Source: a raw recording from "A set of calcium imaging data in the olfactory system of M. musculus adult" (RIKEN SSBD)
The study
In vivo two-photon GCaMP imaging (Olympus FV1000) at several stages of the adult mouse olfactory system, comparing activity during nasal airflow (natural breathing, artificial sniffing or continuous flow) and during odors at several dilutions.

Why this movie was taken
It is one recording of a series pairing benzaldehyde or valeraldehyde with periodic or continuous airflow. Here the labels imply benzaldehyde 1:100 with one artificial sniff per 0.6 s. The target is mitral/tufted cells, inferred to be their dendrites in glomeruli; GCaMP variant not recorded. Both panels show the same 509 x 24 µm strip, 0.66 µm per displayed pixel (enlarged 3x). Top: fluorescence in gray, lightly smoothed. Bottom: dF/F against the mean of 47-52 s, 4 µm blur: black no change, red +30%, yellow +80%, white +150% or more, blue -25%, cyan -50%. 207 frames, 0.106 s apart, each the mean of 3 scans, cover 47.0-68.8 s of a 76 s recording. Odor onset, about 54 s, is only inferred from sampled trials; offset is unknown. No motion or bleaching correction; detector offset not subtracted. Nobody chose it for what it shows.

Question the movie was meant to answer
Does fluorescence in this strip change around the presumed odor time or with the sniff cycle, and if so where, when and in which direction?

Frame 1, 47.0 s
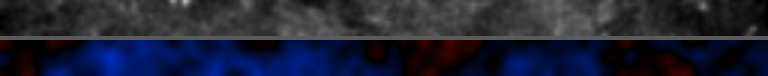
Mitral and tufted cells, the output neurons of the olfactory bulb, should dominate this strip, probably through their apical dendrites. In the mouse, each usually sends one apical tuft into a single glomerulus, where it receives glutamate from sensory axons sharing one odorant receptor. Calcium entering during depolarization and spiking brightens GCaMP, while periglomerular and short-axon cells can restrain the tufts. Glomeruli are typically 50-100 µm wide, so this 509 µm strip could cross several, each tuned differently.

The experiment draws air through the nose about every 0.6 s and presumably adds benzaldehyde near 54 s. Airflow alone can drive the bulb, since some sensory neurons are mechanosensitive, so the test is whether odor adds to, reshapes or suppresses a sniff-locked rhythm.

Now, before odor, the tissue has diffuse resting fluorescence with dimmer gaps, consistent with packed neuropil, though no glomerular border is clear. Calcium signal is moderately below its 47-52 s mean along much of the strip, while a few patches sit slightly above it. Because this frame belongs to the baseline window, the broad dip suggests an ongoing fluctuation, perhaps a trough between sniffs; slight motion or noise could also contribute, and one frame cannot distinguish them.

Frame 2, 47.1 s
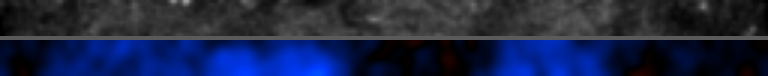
The mitral and tufted dendrites appear to be losing calcium unevenly, with the dip deepening in two separate stretches instead of across the whole strip. One, about 90 µm long and left of centre, and another of about 70 µm right of centre, now average about 15-20% below baseline, with the lowest parts near -25%. The roughly 90 µm between them stays close to its mean, and its earlier slight excess has mostly faded. The far-left tufts stay about 10% low, with little further fall.

These lengths match single glomeruli, so each dimming stretch may be a tuft bundle whose calcium is being cleared after an earlier sniff-driven input, while its neighbour receives weaker or differently timed drive. Inhibition by periglomerular cells could also contribute. The brightest puncta hold their positions, which argues against a sideways shift, but small axial movement could still dim patches. Recovery within about 0.6 s, repeated each cycle, would favour sniff locking.

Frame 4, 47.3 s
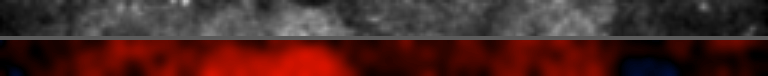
The mitral and tufted dendrites have probably begun another calcium rise driven by airflow, well before the presumed odor. Within about 0.2 s most of the strip swings from below its baseline mean to above it. The roughly 90 µm stretch left of centre changes most, from about -18% to about +21% on average, and the stretch right of centre climbs from about -15% to +13%.

Their order suggests separate glomerular tufts with different timing and strength. The far-left and middle tufts rise first, while the left-of-centre stretch is still below baseline. That stretch then overtakes them, and the middle simply levels off near +7%. The middle therefore seems weakly driven, as well as differently timed; sensory axon latency, sparse airflow-sensitive input or local inhibition could explain it.

The puncta stay in place and the rise is staggered, which makes a uniform shift less likely, though uneven axial motion remains possible. One rise does not yet establish a 0.6 s rhythm.

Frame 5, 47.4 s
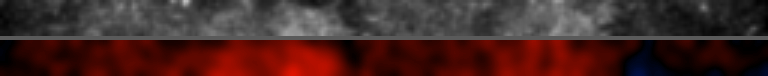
The mitral and tufted dendrites seem to be passing the crest of this calcium rise, with the stretches leaving it at different times. The far-left tufts, among the first to rise, are already fading from about +13% to +9%. The roughly 90 µm stretch left of centre slips slightly from its crest, its two halves together, to about +18%, while the tufts right of centre hold near +14%.

This supports the staggered timing suggested earlier: tufts that received input first may also be the first to clear calcium, while later ones are still near their peak. The two halves of the left-of-centre stretch behave as one unit, as expected if they share one sensory input, although two similarly tuned glomeruli would look the same. A narrow patch farther right remains slightly below its mean, so the strip does not rise as one, although uneven axial motion is still possible. A fall toward baseline over the next few frames would fit a sniff-driven transient.

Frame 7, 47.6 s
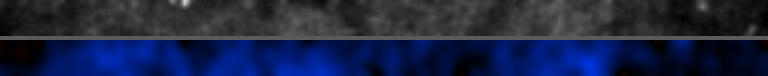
The mitral and tufted dendrites appear to complete one calcium cycle before the odor, falling from their crest to about 12-13% below the mean in the far-left, left-of-centre and right-of-centre tufts within 0.2 s. The order stays uneven: the far-left tufts drop below their mean first, the left-of-centre tufts lose most of their +18% in a single step, and the middle and right-of-centre tufts hold slightly above theirs for that step. About 0.5 s separates this low from the one at 47.1 s, roughly compatible with the 0.6 s sniff, though one interval cannot establish a rhythm.

Ended sensory input, calcium clearance and perhaps periglomerular inhibition could all contribute. The brightest puncta stay within a fraction of a micrometre, so a sideways shift cannot explain the fall, though axial motion coupled to the sniff could add to it. The middle again moves least, reaching only about -5%, which keeps the dips glomerulus-like: strong in some tuft groups and slight in the one between them.

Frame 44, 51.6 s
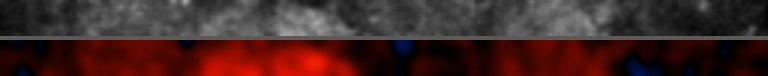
Before the presumed odor, the mitral and tufted dendrites are still cycling around the same mean, with no sign of a lasting shift in calcium. Successive crests, near 50.9-51.0 s and again now, lie about 0.6 s apart, and the whole interval fits a steady 0.60 s period, the sniff interval. In trials of this series with continuous airflow the same strip shows no such rhythm, so pulsed airflow drives it, probably through sensory neurons that respond mechanically to airflow (PMC8007577).

The staggered order also recurs. The far-left tufts lead, and the left-of-centre and right-of-centre tufts follow together about 45 ms later. The roughly 90 µm left-of-centre stretch swings most, from about -20% to +20%, while the middle changes by only a few percent and tends to crest later still. These recurring borders support the glomerulus-like reading. Tufts probably receive sensory input of different strength and latency, shaped by local inhibition.

The far right barely changes and its puncta stay steady, which argues against a uniform focus shift, though sniff-coupled axial motion could still contribute. Any odor effect must therefore stand out against this strong rhythm.

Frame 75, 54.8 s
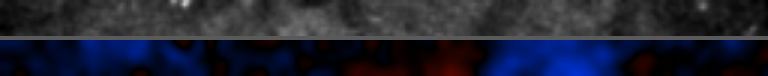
The mitral and tufted dendrites are still running the airflow rhythm around the presumed odor onset, but in the latest fall some tufts depart from it for the first time. The cycle begins normally: calcium reaches a trough near 54.3 s, the far-left tufts rise first, and the left-of-centre and right-of-centre tufts crest together at about +13 to +18% near 54.5-54.6 s, no higher than before.

On the way down, the left-of-centre tufts stop at about -2% and the far-left tufts at about -6%, where the earlier rhythm would put both near -15%. The right-of-centre tufts fall to about -13%, just as that rhythm predicts, and the middle, only slightly above its mean, is within its usual scatter.

The left-of-centre and far-left tufts may therefore be receiving extra input off the beat, either the first benzaldehyde reaching their sensory axons or a mechanical puff as the odor valve opens. There is no sign of added inhibition right of centre. One departing step could still be cycle-to-cycle variation or local motion, though it is large beside the usual cycle-to-cycle scatter and the puncta stay in place.

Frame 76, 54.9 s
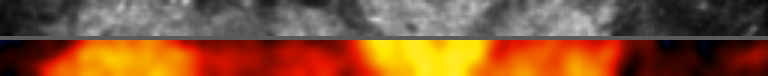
The mitral and tufted dendrites now take up calcium far beyond any earlier airflow crest described here, the first convincing sign that benzaldehyde has joined the sniff drive. Within 0.1 s the middle, about 85 µm wide and formerly the weakest cycler, leaps from slightly above its mean to about +78%. The far-left tufts reach about +60%, and the right-of-centre tufts swing from -13% to about +48%. The far right barely responds.

This reordering suggests odorant tuning: sensory axons carrying benzaldehyde-sensitive receptors probably release glutamate nearly together. The surge comes off the beat, where the airflow rhythm should be at its trough. The left-of-centre tufts show this best: they climb to about +23%, an ordinary airflow height, when about -19% was due. A similar off-beat rise there accompanies the start of valeraldehyde in other trials, so a puff from the opening odor valve may reach these airflow-sensitive tufts; a brief odor response could look the same.

The brightest puncta keep their brightness and place while only certain stretches surge across sharp borders, which tissue motion cannot readily explain.

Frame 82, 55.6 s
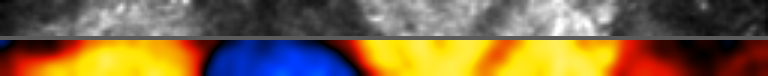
Benzaldehyde appears to recruit some glomeruli on each sniff while suppressing another. The right-of-centre tufts jump from about +48% to +110% at 55.0-55.1 s, just after the middle tufts, which reach about +97%. Far-left tufts fall to baseline by 55.5 s, while the middle and right-of-centre tufts still hold about +30% and +50%, probably residual calcium or prolonged input. All three surge again at 55.6 s to about +75-90%, back in step with the sniff rhythm.

The left-of-centre tufts, previously the strongest airflow cyclers, lose their off-beat rise at once. They slide from about +23% through their mean near 55.2 s, when an airflow crest of about +20% was due, and on to about -17%, and they miss the next sniff too. They dipped as low before odor, so the missing crests are the stronger evidence for suppression. Short-axon and periglomerular cells driven by the active neighbours could inhibit them, or odor could reduce their sensory input. In other mouse bulbs, odors excite some mitral/tufted glomeruli and suppress others in the same field (PMC11908152). Opposite changes across a sharp border, with puncta in place, argue against motion alone; later sniffs must show whether suppression lasts.

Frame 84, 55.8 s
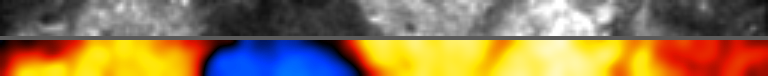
The second odor sniff now crests in sequence, and the far-right tissue joins it late. Far-left and middle tufts peak together near +100-105% at 55.7 s, and by 55.8 s have fallen to about +75% and +88%, while right-of-centre tufts stay near +110%. Odor thus keeps the far-left-before-right-of-centre order seen with airflow alone, but it changes the middle, which tended to crest last with air and now crests with the leaders. Strong benzaldehyde-sensitive input probably brings these tufts to threshold sooner.

The far right, which I described as barely responding at first, jumps from about +8% to +27% in 0.1 s and reaches about +31%. It is still rising while the far-left and middle tufts fall, so scattered light from them explains it poorly; weaker, later sensory input is more likely, though light from the right-of-centre tufts or small axial motion could contribute.

The left-of-centre tufts sink slightly further, to about -22%, as the others peak. That strengthens the case for suppression across this sniff, probably by interglomerular inhibition or reduced sensory input.

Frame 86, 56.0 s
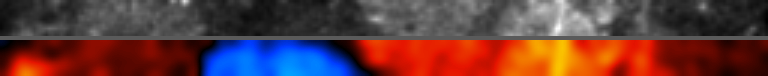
The odor-driven tufts are now clearing calcium between sniffs, in roughly the order they peaked. Within 0.2 s the far-left tufts fall from about +75% to +13%, the middle from about +90% to +30%, and the right-of-centre tufts, last of the three to crest, from about +110% to +52%. The far right also falls back to about +11%, so its late response was brief. Sensory glutamate release has probably waned with the end of the inhalation, letting pumps and exchangers lower calcium.

One thin process in the right-of-centre tufts keeps about +70%, perhaps a dendritic trunk that clears calcium more slowly than fine branches, although it also started higher.

The left-of-centre tufts sink to about -28% with no rebound as their neighbours quieten, so any inhibition outlasts the peak of neighbouring activity; reduced sensory input remains possible. Fading along the whole strip could include slight axial motion, but several puncta stay visible and in place.

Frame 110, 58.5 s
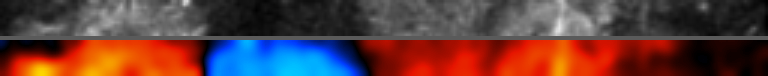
Benzaldehyde now drives a repeating but still weakening pattern: three tuft groups follow every sniff, while the left-of-centre group stays silenced. Far-left tufts still crest near +98% around 58.0-58.1 s, much as they did at 56 s, but crests in the middle have fallen from about +105% at 55.7 s to +71%, and right of centre from about +118% at 56.3 s to +95%. By the 58.4 s trough, the middle is back near its mean and right of centre keeps only about +25%. The decline differs between glomeruli, so it probably reflects each glomerulus's own sensory adaptation or inhibition; in anesthetized mice, glomerular habituation after a 30 s odor was mainly peripheral (PMC4585128).

The left-of-centre tufts average about -32 to -37%, with only a 2-4 point ripple left of the rhythm that carried them from about -20% to +20% before odor. Steady interglomerular inhibition or lost sensory drive could explain this; GCaMP near its floor could hide small fluctuations. Their flatness beside strongly cycling neighbours also shows that sniff-coupled motion adds little to the signal here.

Relative timing persists: the far right joins late, right of centre fades after its neighbours, and far-left tufts now lead the next rise.

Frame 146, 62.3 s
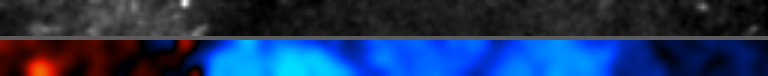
Benzaldehyde's drive ends abruptly near 60.9 s, and the three-glomerulus pattern then collapses to one. Through 60.6 s the middle and right-of-centre tufts still follow each sniff, with crests shrunken to about +43% and +71%. Both then fall through their means by about 61 s, miss the next sniff entirely, and settle near -29% and -34% without even their airflow rhythm. The far-right response stops at the same time. Two groups and a weak responder stopping together fit odor offset better than gradual adaptation, and responses end at nearly the same time in other benzaldehyde trials. The deep dip would then be an aftereffect, perhaps adapted sensory axons or lingering inhibition.

The far-left tufts still answer every sniff, cresting near +80% at 61.4 s and +75% at 62.1 s and clearing within about 0.4 s. With continuous airflow, these tufts in other trials stop with the rest, so their continued response needs airflow pulses. Residual benzaldehyde carried in by each sniff, or sensory neurons left more sensitive to airflow, could explain it.

The left-of-centre tufts stay lowest, near -40%, with the sniff ripple almost gone. The living rhythm beside them argues against lost airflow or bleaching, and steady puncta argue against a focus shift.

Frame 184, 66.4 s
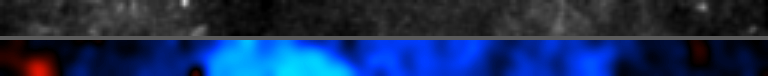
The far-left aftereffect is dying away sniff by sniff while the right-of-centre tufts escape suppression. Far-left crests shrink steadily, from about +64% at 62.7 s through +32% at 64.5 s to about +5% at 66.3 s, and their troughs sink to about -15%, so the swing left is about as large as the airflow rhythm before odor. A smooth decline over some 5 s fits residual benzaldehyde being cleared with each sniff, or a fading rise in sensory excitability.

Right of centre, sniff-locked crests first reappear faintly near 62.7 s and climb from about -28% to -13%, with troughs recovering from about -34% to near -25%, nearly in step with the far-left tufts. Their bright process is visible again, so this suppression is at least partly reversible. Weaker inhibition or recovering sensory drive could explain it.

The middle recovers less, moving between about -20% and -25%, and left-of-centre tufts stay flat near -40%. Such unequal recovery, with the far right near its mean, argues against uniform bleaching. One far-left spot that crested near +100% at 62 s now reaches only about +30%, so it too is draining, slightly behind its surroundings.

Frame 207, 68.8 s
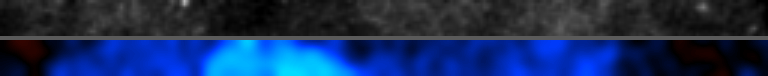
The mitral and tufted dendrites end the movie only partly recovered, and the far-left tufts, the last to respond strongly, have now lost most of their rhythm too. Over one sniff most of that stretch stays between about -15 and -20%; only its outer edge sits near its mean, and its bright spot has faded. So the airflow-sized swing I noted at 66.4 s did not last. All three odor-excited groups have thus passed from excitation to suppression, this one last, probably through sensory-axon adaptation or lingering inhibition.

The middle has overtaken the right-of-centre tufts in recovery. It rises from about -19% to -9%, while they rise from about -23% to -14%, both cresting near 68.5-68.7 s. This suggests that sniff drive continues but is weak.

The left-of-centre tufts stay flat near -40%, so their suppression outlasts the neighbours' strong responses. This weakens inhibition that requires ongoing strong neighbour activity; lost sensory drive fits better. Yet with continuous airflow, where there was no rhythm to lose, the same tufts also fell below baseline with benzaldehyde, to about -20%, so a steady airflow drive or resting activity must be reduced as well. The near-mean far right argues against uniform bleaching.

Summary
Mitral and tufted dendrites in separate glomeruli probably receive sensory input with each sniff, while local interneurons shape their output. Before odor (47-54.7 s), calcium rose and fell every 0.60 s, most strongly in the left-of-centre tufts (about ±20%) and hardly at all in the middle. From 54.8-54.9 s, off the airflow beat, far-left, middle and right-of-centre tufts began much larger responses, then sniff-paced, reaching about +100 to +118% by 56.3 s. The left-of-centre tufts rose briefly at this onset (to about +23%), then sank, lost their rhythm, and averaged about -35% by 58.5 s.

Middle and right-of-centre crests shrank over ten sniffs, then stopped abruptly near 60.9 s and gave way to about -30% within a second. The far-left tufts kept answering sniffs, with crests falling from +80% to near their mean by about 66 s. At 68.8 s recovery was incomplete, and left-of-centre tufts stayed lowest, near -40%.

Odor therefore very probably ended near 60.9 s. A repeat benzaldehyde trial ends at the same time and two continuous-airflow trials within about 0.2 s of it. The later suppression and the far-left responses are then aftereffects.

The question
The movie answers this clearly for the fluorescence changes, but only partly for their cause. Fluorescence follows the sniff period before odor; in continuous-airflow trials that rhythm is absent, so airflow pulses drive it. Near the presumed odor time it rises in three stretches (54.9 s) and, after a brief rise, falls left of centre (from 55.2 s); the far right responds weakly and late. Suppression follows the excitation in the middle and right of centre from about 61 s, and far left by about 67 s.

A repeat trial shows the same pattern, and valeraldehyde trials do not silence the left-of-centre rhythm, so the lasting pattern is specific to benzaldehyde. Sharp borders, opposite signs and puncta that stay within about a micrometre argue against motion or bleaching. However, odor timing is inferred, no airflow trace is shown, and unsubtracted detector offset makes percentages approximate.

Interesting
1. The strongest airflow cycler became the most suppressed stretch and stayed low after its neighbours quietened. Benzaldehyde may remove airflow-driven sensory input or recruit long-lasting inhibition, for example through short-axon cells that link glomeruli (PMC7304284). With continuous airflow, where there was no rhythm to lose, it still fell, to about -20%. I am confident of the suppression, unsure of the mechanism. Imaging glutamate release there, then blocking GABA receptors locally, would help separate these.

2. After the odor, the far-left tufts kept responding for about 5 s, but only when airflow was pulsed; under continuous airflow they stopped at once. Residual benzaldehyde carried in by each sniff, or sensory neurons left more sensitive to airflow, could explain it. I am confident of the difference, unsure of the cause. Measuring odor in the nose after offset, or switching to continuous airflow at offset, would test it.

3. Far-left tufts led right-of-centre tufts by about 45 ms with air and with odor, while the middle moved from last to nearly first when odor came. Sensory latency or strength of input may set the order. I am moderately confident within this trial, but the air lead was only about 25 ms in the repeat and absent before odor in one valeraldehyde trial, so the order is not fixed. Faster imaging aligned to measured airflow would test it.

4. The left-of-centre tufts rose off the beat at onset with benzaldehyde and with valeraldehyde alike. A pressure puff from the odor valve may excite these airflow-sensitive tufts. I am moderately confident; a blank valve opening would test it.

